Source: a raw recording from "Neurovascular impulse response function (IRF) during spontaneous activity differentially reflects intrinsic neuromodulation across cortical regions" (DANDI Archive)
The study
The authors image the dorsal cortex of awake, head-fixed mice through cranial windows, track arousal by pupil, whisking and body movement, and ask whether the coupling between neuronal activity and blood changes depends on neuromodulation.

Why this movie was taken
It is one of many resting-state recordings, not chosen for its content; no stimulus. Female Thy1-jRGECO1a mouse with EEG electrodes, windows over both hemispheres, anterior up (the picture may be rotated or mirrored). Left: population neuronal calcium (jRGECO1a), -6.9 to +9.0% dF/F. Middle: norepinephrine (GRAB-NE), -3 to +3%. Right: total haemoglobin (blood volume), -2 to +2 uM. Same field in each; brighter is above that pixel's clip median; black is outside exposed cortex. 181 frames, 0.3 s apart, 0-54 s; middle and right have every second frame interpolated. Smoothed; single cells not resolved; haemoglobin-corrected, but vessel artefacts can remain; no motion or bleaching correction by the movie makers. Scale not recorded. Pupil is 21-23% of eye diameter until 28 s, then 24-32%; body movement is largest at 2-4 and 28-30 s.

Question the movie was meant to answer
How do calcium, norepinephrine and blood volume vary over the cortex at rest, and how do they relate to each other and to arousal?

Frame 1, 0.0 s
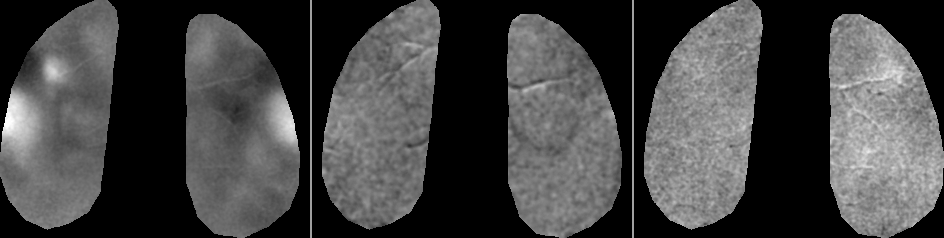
The dorsal cortex of an awake mouse is being read out at three levels. Thy1-driven jRGECO1a reports calcium in excitatory pyramidal neurons, pooled over many cells and their processes. GRAB-NE reports extracellular norepinephrine, which in cortex comes from the widely branching axons of the locus coeruleus. Total haemoglobin reports blood volume, set largely by the calibre of pial and penetrating vessels. In other work, local activity dilates arterioles and blood volume rises about a second later, while norepinephrine can constrict vessels and also changes neuronal excitability. The recording asks how these signals fit together as arousal drifts without a stimulus.

At this moment arousal is low, judging by the small pupil, yet the neurons are active in patches. Pyramidal populations at the lateral edge of both hemispheres fire together, probably in somatosensory, perhaps whisker, cortex; their near-mirror placement suggests callosal coupling or shared input. A smaller, more anterior focus is active in one hemisphere without an equally strong partner. Norepinephrine is nearly even and close to its median, so no broad release is evident. Blood volume shows no matching lateral patches, though one hemisphere sits slightly higher; a vascular response to this calcium may still be pending. The thin lines follow vessels and probably include residual artefact.

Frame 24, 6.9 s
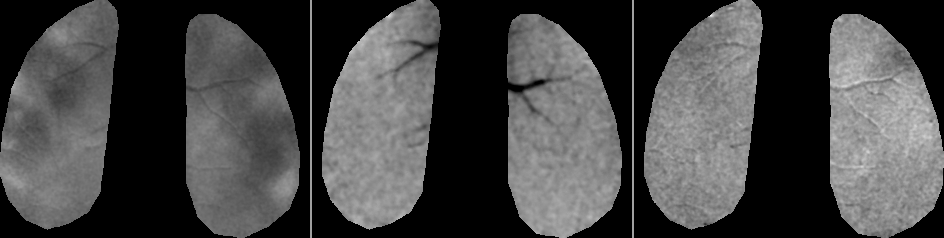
Pyramidal populations switch between active and quiet states within about a second, and local vessels appear to follow. By 1.2 s the lateral patch seen at 0 s has fallen well below its median in one hemisphere, consistent with a synchronous quiet period, while anterolateral cortex fires on both sides. Blood volume rises over those anterolateral areas by 2.1-2.4 s, spreads across most exposed cortex by 3.0 s and is gone by 4.2 s. Its first place and lag fit arteriolar dilation driven by local firing, joined by a wider change around the body movement; the initial lateral patches leave no equally clear rise. At 5.4 s near-mirror lateral foci fire strongly while anterolateral cortex is silent.

GRAB-NE dips anteriorly at 2.4-3.6 s in a vessel-like pattern, then overshoots to about 1% above median across both hemispheres from 4.2 to 5.4 s, just after the movement and whisking. Norepinephrine release is plausible, but the pupil stays small, and a norepinephrine-insensitive sensor in another mouse also brightens in the seconds after whisking. Blood or movement effects could therefore contribute, as they clearly do in the branching dark vessels at 6.9 s.

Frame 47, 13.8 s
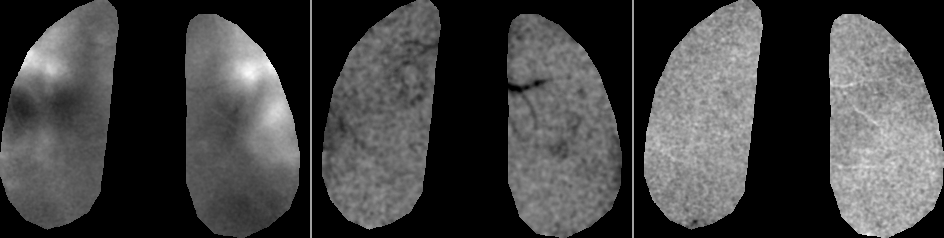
Pyramidal populations keep trading activity between cortical territories, often on both sides together. At 8.1 s lateral cortex is active in both hemispheres while medial cortex falls well below its median; by 9.3 s patches of that medial cortex are active and much of the lateral band is quiet. Such reversals fit alternating synchronous active and quiet states, probably coordinated by callosal and thalamic input. The symmetry is incomplete: at 12.6 s broad activity favours one hemisphere, and at 13.8 s paired anterolateral foci fire while a more posterior lateral patch is active on one side and its counterpart is quiet.

Blood volume swings over most of the cortex, low at 7.8 and 12.6 s, but its rises start where neurons have just fired. Anterior cortex, active at 8.7 s, fills first at 9.3-9.6 s, reaching about 0.9 uM against 0.2 uM posteriorly. The rise at 13.8 s is strongest in one hemisphere's posterior cortex, active at 13.2 s. Local dilation on top of shared vascular tone fits both.

GRAB-NE mostly moves oppositely, though at 9.6 s it darkens only anteriorly. Norepinephrine-driven constriction is possible, but the steady pupil and dark vessels at 9.3 and 13.8 s make residual haemoglobin absorption at least as likely.

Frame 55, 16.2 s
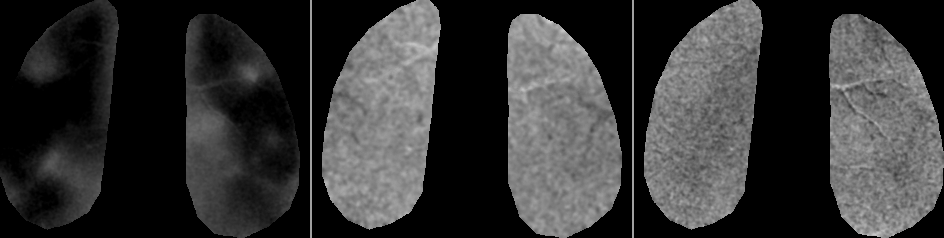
Pyramidal populations pass through a rapid run of active states and then fall quiet across most of both hemispheres. Lateral foci fire on both sides at 14.1 s, calcium is broadly raised by 14.7 s, and by 15.0 s activity has broken into several medial and posterior patches, stronger in one hemisphere. Near-mirror anterolateral foci fire at 15.9 s. Within 0.3 s calcium is far below median nearly everywhere, sparing only weak patches. Falling blood volume should reduce absorption, so it does not readily explain this drop. A synchronous pause in firing is likely, as in low-arousal cortex elsewhere, and fits the small pupil.

Blood volume falls from 13.8 to 14.4 s and then stays near its median. The broad firing of 14.7 s brings no cortex-wide rise, but the most active patch gains about 0.2 uM over the rest of the cortex within a second, so local dilation may be present though small.

GRAB-NE rises unevenly, up at 15.0 s, down at 15.6 s and up again at 16.2 s. Norepinephrine release is a poor match for such jumps, and GRAB-NE along the vessels swings from dark at 15.0 s to bright at 16.2 s, so residual absorption or movement probably contributes.

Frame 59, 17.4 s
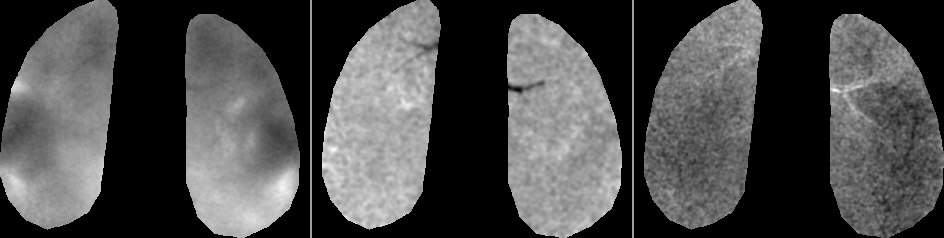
Pyramidal populations leave the quiet state region by region. Most cortex is still far below median at 16.5 s, with one weak lateral focus. By 16.8 s lateral cortex is active on both sides while anterior cortex stays silent. At 17.1 s this reverses: anterolateral cortex fires, more strongly in one hemisphere, and the lateral territory falls quiet. By 17.4 s near-mirror posterolateral foci are active and posterior cortex is raised. This could be a wave of active states or successive thalamic and callosal recruitment; 0.3 s sampling cannot separate them.

Blood volume falls to about 0.5 uM below median by 16.8 s, half a second after the quiet state began, and stays low in central and posterior cortex as calcium recovers. Arterioles losing their dilating drive during the pause could explain this. Blood volume is slightly higher anteriorly at 17.4 s, too soon to credit to the 17.1 s firing.

GRAB-NE rises broadly by about 1% between 16.8 and 17.4 s. Norepinephrine release is possible, but the pupil is still small, and vessels turning dark in GRAB-NE while bright in haemoglobin again point to residual absorption.

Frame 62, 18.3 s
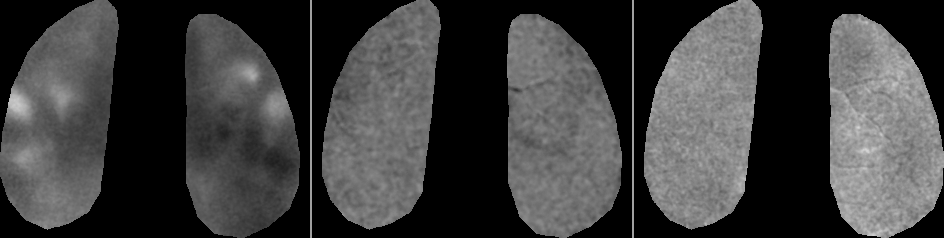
Pyramidal populations hand activity from posterior cortex to lateral and more anterior territories. Posterior cortex falls back by 17.7 s, while a lateral focus fires in one hemisphere and becomes a lateral strip by 18.0 s, joined by near-mirror central patches. By 18.3 s activity is confined to compact foci on both sides; one hemisphere's medial and posterolateral cortex is far below median while the other keeps a posterolateral focus. Shared callosal or thalamic drive probably aligns the pairs, but each hemisphere can evidently enter a quiet state locally.

Blood volume recovers across both hemispheres, mostly by 18.0 s. This could be dilation following the firing at 17.1-17.4 s, but the rise is far broader than the foci, so shared vascular tone remains plausible. GRAB-NE falls as blood volume rises. Withdrawal of norepinephrine could relax vessels, yet vessels turn dark in all three signals at 18.0 s, suggesting slight movement or residual absorption, and the small pupil shows no arousal shift.

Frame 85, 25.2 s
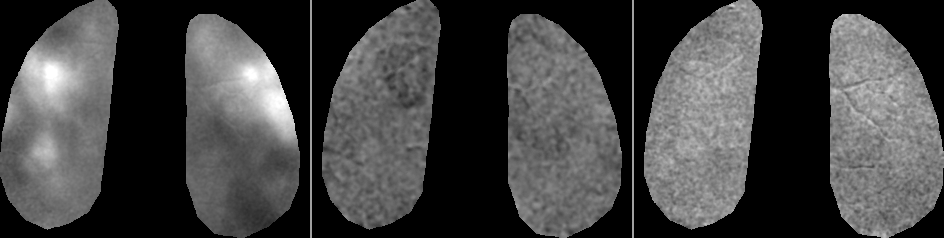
Anterior pyramidal populations repeatedly enter quiet states while cortex behind them stays active, then rejoin in force. First, lateral firing switches hemispheres within 0.3 s, from one side at 18.6 s to the other at 18.9 s. At 19.5 s anterolateral cortex is far below median on both sides, yet one hemisphere keeps a strong lateral focus and a curved band behind it. Posteromedial cortex is raised bilaterally at 20.7 s, and anterolateral cortex is quiet again at 21.6 s. By 25.2 s anterolateral foci fire strongly on both sides, while posterolateral cortex is active in one hemisphere and suppressed in the other. Shared thalamic or callosal drive probably pairs the foci, with local circuits setting each side's quiet state.

Blood volume dips broadly at 19.8 s, one of its lowest points, and at 22.2 s, so shared vascular tone remains likely. By 24.6-25.2 s it is higher in anterior and central cortex, roughly where anterolateral foci have been firing since 24.3 s, which fits some local dilation.

GRAB-NE mostly moves oppositely, but it hardly rises during the deep 19.8 s dip and both are fairly high at 21.6 s, so the opposition is not strict. The anteromedial GRAB-NE patch, vessel-patterned and bright at 19.5 s, is dark at 25.2 s, probably from residual absorption; the pupil remains small.

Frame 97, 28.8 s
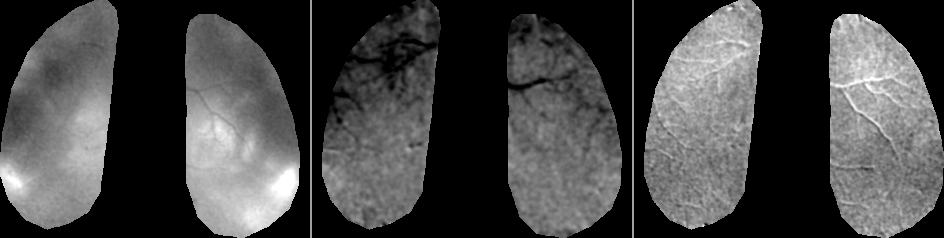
Pyramidal activity stays anterior for about three seconds, then moves to posterior cortex as the mouse starts to move and its pupil begins to widen. Anterolateral cortex fires strongly in one hemisphere at 25.8 s, and lateral or anterolateral foci fire on both sides at 26.7, 27.3 and 27.9 s. By 28.8 s posterior cortex is broadly active on both sides, with intense near-mirror posterolateral foci, while anterolateral cortex is quiet. Movement-related or arousal input could recruit this pattern, but similar reversals occurred without an arousal shift, so one coincidence is weak evidence.

Blood volume begins to rise over anterolateral cortex by 26.4 s and stays highest there on both sides through 28.5 s, reaching 0.8-0.9 uM at 27.6 s against about 0.2 uM posteriorly. It keeps to the territory of the sustained firing and trails it by about a second, a clear match to local arteriolar dilation.

GRAB-NE darkens over the same anterior region, to about 2% below median at 27.6 s, before body movement picks up, then along vessels that turn bright in haemoglobin at 28.8 s. Residual absorption explains this better than falling norepinephrine, though a real fall cannot be excluded; no clear release accompanies the early pupil widening.

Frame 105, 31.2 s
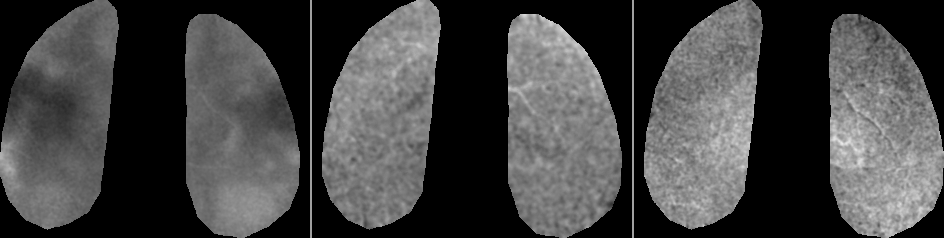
Pyramidal populations build to a strong, broad active state as the mouse moves, then fall quiet as movement ends. One hemisphere's central patch strengthens from 28.8 to 29.7 s beside persistent posterolateral foci, while the other hemisphere's medial cortex rises more diffusely. Body-related sensory or motor input is a plausible driver, perhaps to limb or trunk cortex. The central patch collapses between 30.0 and 30.3 s, partly refires as compact foci at 30.9 s, and by 31.2 s lateral cortex is well below median bilaterally. The wider pupil has therefore not abolished synchronous quiet states.

Blood volume becomes high by 29.7-30.0 s, strongest centrally and posteriorly in the hemisphere with the stronger calcium, about a second after firing began there. Local arteriolar dilation probably contributes, alongside a wider vascular change. It then falls, first anteriorly.

GRAB-NE becomes more even and slightly higher by 31.2 s. Some norepinephrine release is possible, but anterior vessels flip from dark to bright by 30.0 s, favouring movement or residual absorption.

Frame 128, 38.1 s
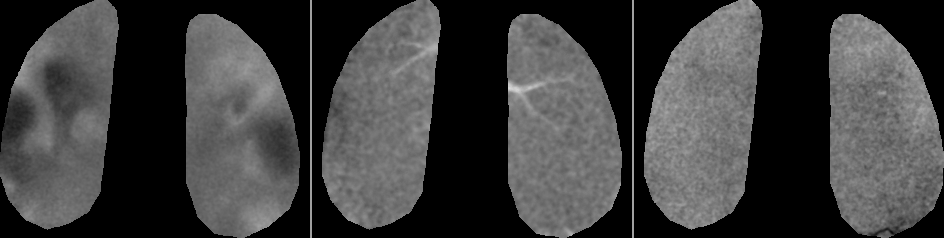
Pyramidal populations keep alternating between active and quiet states as the pupil narrows again to 24%, and the hemispheres sometimes take opposite states. At 32.4 s a lateral-to-central territory is far below median on both sides while posterolateral foci fire; by 33.6 s the contrast has softened. At 34.8 s one hemisphere fires strongly across its lateral and anterolateral cortex while the opposite lateral cortex, active at 34.2 s, is quiet. Callosal coupling therefore does not impose symmetry; local recurrent excitation, then fatigue or inhibition, could produce the reversal. Symmetry returns at 36.6 s, when near-mirror lateral territories fire intensely together. By 38.1 s quiet patches are compact, with an active strip separating two of them, so neighbouring circuits can go quiet separately.

Blood volume falls from its movement-related high by 32.4 s and recovers briefly at 33.6 s. After the 34.8 s firing it falls over the quiet side but much less over the active one, leaving the active lateral cortex about 0.3 uM higher by 35.4-36.0 s. Local coupling thus acts within a wider fall in vascular tone.

GRAB-NE is nearly even across tissue but dips broadly at 34.2 and 37.8 s. Anterior vessels flip from dark at 33.6 s, when haemoglobin along them is bright, to bright at 38.1 s, again suggesting residual absorption or movement rather than norepinephrine release.

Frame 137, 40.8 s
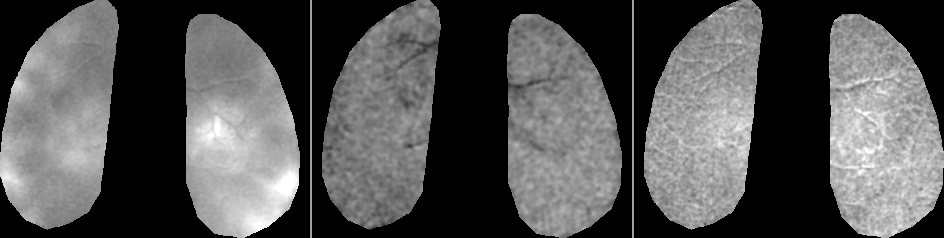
Pyramidal populations leave a patchy quiet state and build a sustained active state in central and posterior cortex as the mouse moves and whisks again. Small lateral foci fire in both hemispheres at 38.4 s, but one hemisphere's anterior cortex falls quiet by 39.0 s. By 39.6 s, central cortex and posterolateral foci are active on both sides; the central patch peaks at 39.9 s, stronger in one hemisphere, and persists to 40.8 s as anterior cortex stays comparatively low. This repeats the pattern of 28.8-29.7 s, and again whisking is near its highest and the pupil widens, from 24 to 30%, although body movement is weaker. Arousal or whisking-related input is therefore a likely driver, with recurrent cortical or thalamocortical excitation perhaps sustaining it.

Blood volume rises gradually from 39.6 s and is high by 40.8 s, strongest around the more active central patch and weaker over its partner. The roughly one-second lag and spatial match support local arteriolar dilation on top of a wider vascular rise.

GRAB-NE dips at 40.2 s, especially anteromedially, and is back near its median by 40.8 s; its vessels turn dark as haemoglobin along them brightens. Less norepinephrine could favour dilation, but residual absorption remains likelier.

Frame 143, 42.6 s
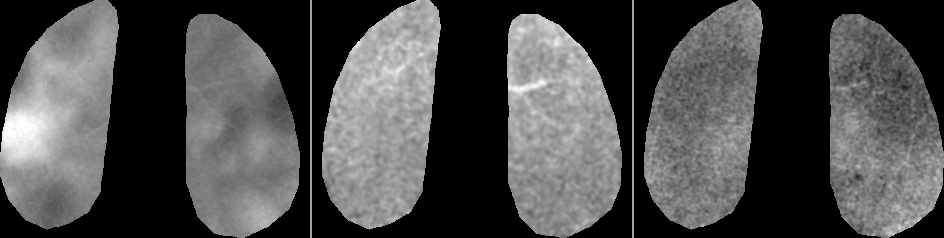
Pyramidal populations end the sustained central-posterior active state in two steps, and strong firing then switches hemispheres. The central patches and posterolateral foci weaken from 41.1 to 41.7 s, then refire at 42.0 s, most strongly across the central and posterior cortex of the previously dominant hemisphere. That state collapses within 0.3 s, and by 42.6 s a large lateral territory fires in the other hemisphere, where cortex had been near its median at 42.3 s, while the opposite lateral cortex stays near median. A rebound of local recurrent excitation is plausible.

Blood volume falls sharply between 42.0 and 42.6 s, most in anterior cortex on both sides, where calcium had been comparatively low; posterior cortex retains more, perhaps because dilation outlasts firing. The fall also spans much of the cortex, suggesting shared vascular tone.

GRAB-NE rises broadly by about 1.5% over the same 0.6 s, just after the strongest whisking and as the pupil nears its widest, 30-32%. Phasic firing of noradrenergic axons accompanies such dilations elsewhere (PMC5105162), so release, perhaps constricting vessels, is plausible. The simultaneous fall in blood volume and vessels flipping from dark to bright keep residual absorption or movement as an alternative.

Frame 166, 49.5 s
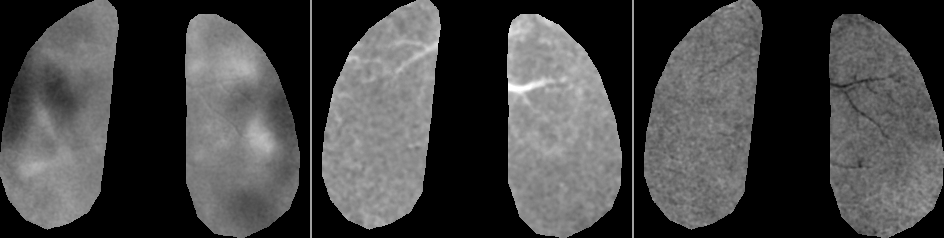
Pyramidal populations pass from a mainly anterior and lateral quiet state through a series of mostly paired active states. By 43.8 s the lateral firing of 42.6 s has collapsed and anterior cortex is low on both sides. Near-mirror lateral foci fire at 45.3 s around silent medial central cortex, and anterolateral foci follow at 46.2 s with lateral cortex quiet; by 47.1 s this has reversed. At 48.0 s firing is broad but mainly in one hemisphere. Strong anterolateral foci pair again at 49.2 s, yet at 49.5 s one hemisphere's lateral focus fires while the other's lateral cortex is suppressed. Callosal or thalamic input probably aligns the pairs, with local circuits setting each side's timing.

Blood volume recovers by 45.0 s and falls deeply on both sides at 48.0 s despite the one-sided firing, so shared vascular tone dominates.

GRAB-NE makes its largest rise, 1-1.7% above median across both hemispheres from 42.9 to 44.1 s, while the pupil is widest. It then falls by 45.0 s but mostly stays slightly raised. The deeper blood-volume fall at 48.0 s brings only about 0.4%, so absorption alone does not readily explain the size, and norepinephrine release is plausible. The haloes beside dark anterior vessels at 43.8 s still show imperfect correction or movement.

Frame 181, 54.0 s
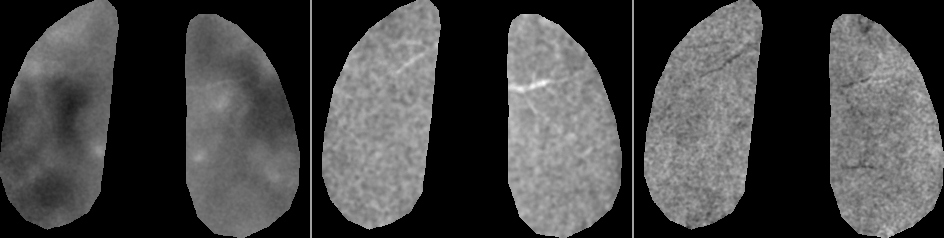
Pyramidal populations end the recording with an intense, bilateral active state followed by patchy quiet. At 50.4 s lateral foci fire in the hemisphere whose lateral cortex had been suppressed, while the other's posterior cortex goes quiet; at 50.7 s lateral foci fire on both sides, and by 51.6 s a strong posterolateral patch is active in that other hemisphere. At 52.5 s near-mirror lateral and anterolateral territories, probably somatosensory, fire together among the strongest of the movie, while posterior cortex stays low; 0.3 s later activity has moved to medial, central and posterior cortex. Shared thalamic or callosal drive could synchronise the sides. By 53.4 s this has collapsed, and by 54.0 s quiet patches differ between hemispheres, perhaps reflecting local fatigue or inhibition.

Blood volume is high at 51.6 s, about a second after the bilateral firing of 50.7 s, and low during the 52.5-52.8 s burst, so shared vascular tone probably sets part of those swings. Its recovery at 53.4 s, about a second after the burst and weaker posteriorly, fits some local dilation.

GRAB-NE dips at 51.6 s, opposite to blood volume, and its vessels brighten sharply at 52.5 s. Residual absorption or movement explains this better than norepinephrine release.

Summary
Awake mouse cortex at rest alternates between synchronous active and quiet states. Pyramidal populations, read by jRGECO1a, switch territory in under a second. Lateral foci fire on both sides at 0 s, most cortex goes quiet at 16.2 s, and central-posterior cortex fires strongly at 28.8-30.0 and 39.6-42.0 s, both times as the mouse moves, whisks and its pupil widens. Near-mirror lateral territories fire at 36.6 and 52.5 s. Shared thalamic or callosal input probably pairs the hemispheres, but they take opposite states at 18.6, 34.8 and 49.5 s.

Blood volume combines broad swings, probably shared vascular tone, with local rises that follow firing by about a second, as expected if arterioles dilate near active neurons. Similar local and global parts, the global one linked to pupil size, are known in mouse visual cortex (PMC4922613). GRAB-NE mostly moves opposite to blood volume; its largest rise, at 42.9-44.1 s, comes as the pupil is widest. Quiet states persist throughout.

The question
The movie answers this partly. Calcium varies as fast, regional, often bilateral patches, whereas blood volume and GRAB-NE vary mainly as broad swings. Once the swings shared by the whole cortex are removed, regional blood volume follows regional calcium at 0.9-1.2 s (mean correlation 0.38, shuffled at most 0.10), about equally before and after 28 s; three other recordings from two mice show the same lag. Individual responses remain uneven: 40.8 s shows a good spatial match, the 0 s patches none. Calcium and blood volume are highest during the two pupil-widening bouts. GRAB-NE tends to rise about two seconds after whisking, but a norepinephrine-insensitive sensor in another mouse does too and fluctuates almost as widely. Residual absorption or movement therefore explains much of GRAB-NE here, although the 43 s rise is large for the blood-volume fall beside it. Two modest arousal shifts cannot show whether neuromodulation alters coupling.

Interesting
First, central and posterolateral cortex form a recurring active pattern at 28.8-30.0 and 39.6-42.0 s, with both bouts of whisking and pupil widening; weaker versions appear without them. A larger dilation in another recording of this mouse recruits the same territory nearly equally on both sides, so the one-sided strength here may not be fixed. It could be an arousal- or whisking-driven network. I am fairly sure of the recurrence, less of the cause. Test by clustering all runs, mapping sensory areas and silencing thalamus.

Second, lateral firing switches hemispheres within 0.3-0.6 s at 18.6-18.9 and 34.2-34.8 s, and dominance switches at 42.0-42.6 s. Callosal inhibition or independent local fatigue could produce this; elsewhere, callosal coupling of barrel cortices weakens during whisking (PMC8253780). The switches are clear, but few enough to be chance. Test with lagged correlations against shuffled data and callosal silencing.

Third, blood volume rises more over cortex active for about a second or longer than after briefer firing (roughly 0.3 against 0.1 uM above the rest). Even the brief one-sided firing at 34.8 s leaves its side about 0.3 uM above the other. Dilation may integrate activity over time, but many long events belong to the arousal bouts. My confidence is moderate. Test with graded optogenetic activation while imaging arteriole diameter.

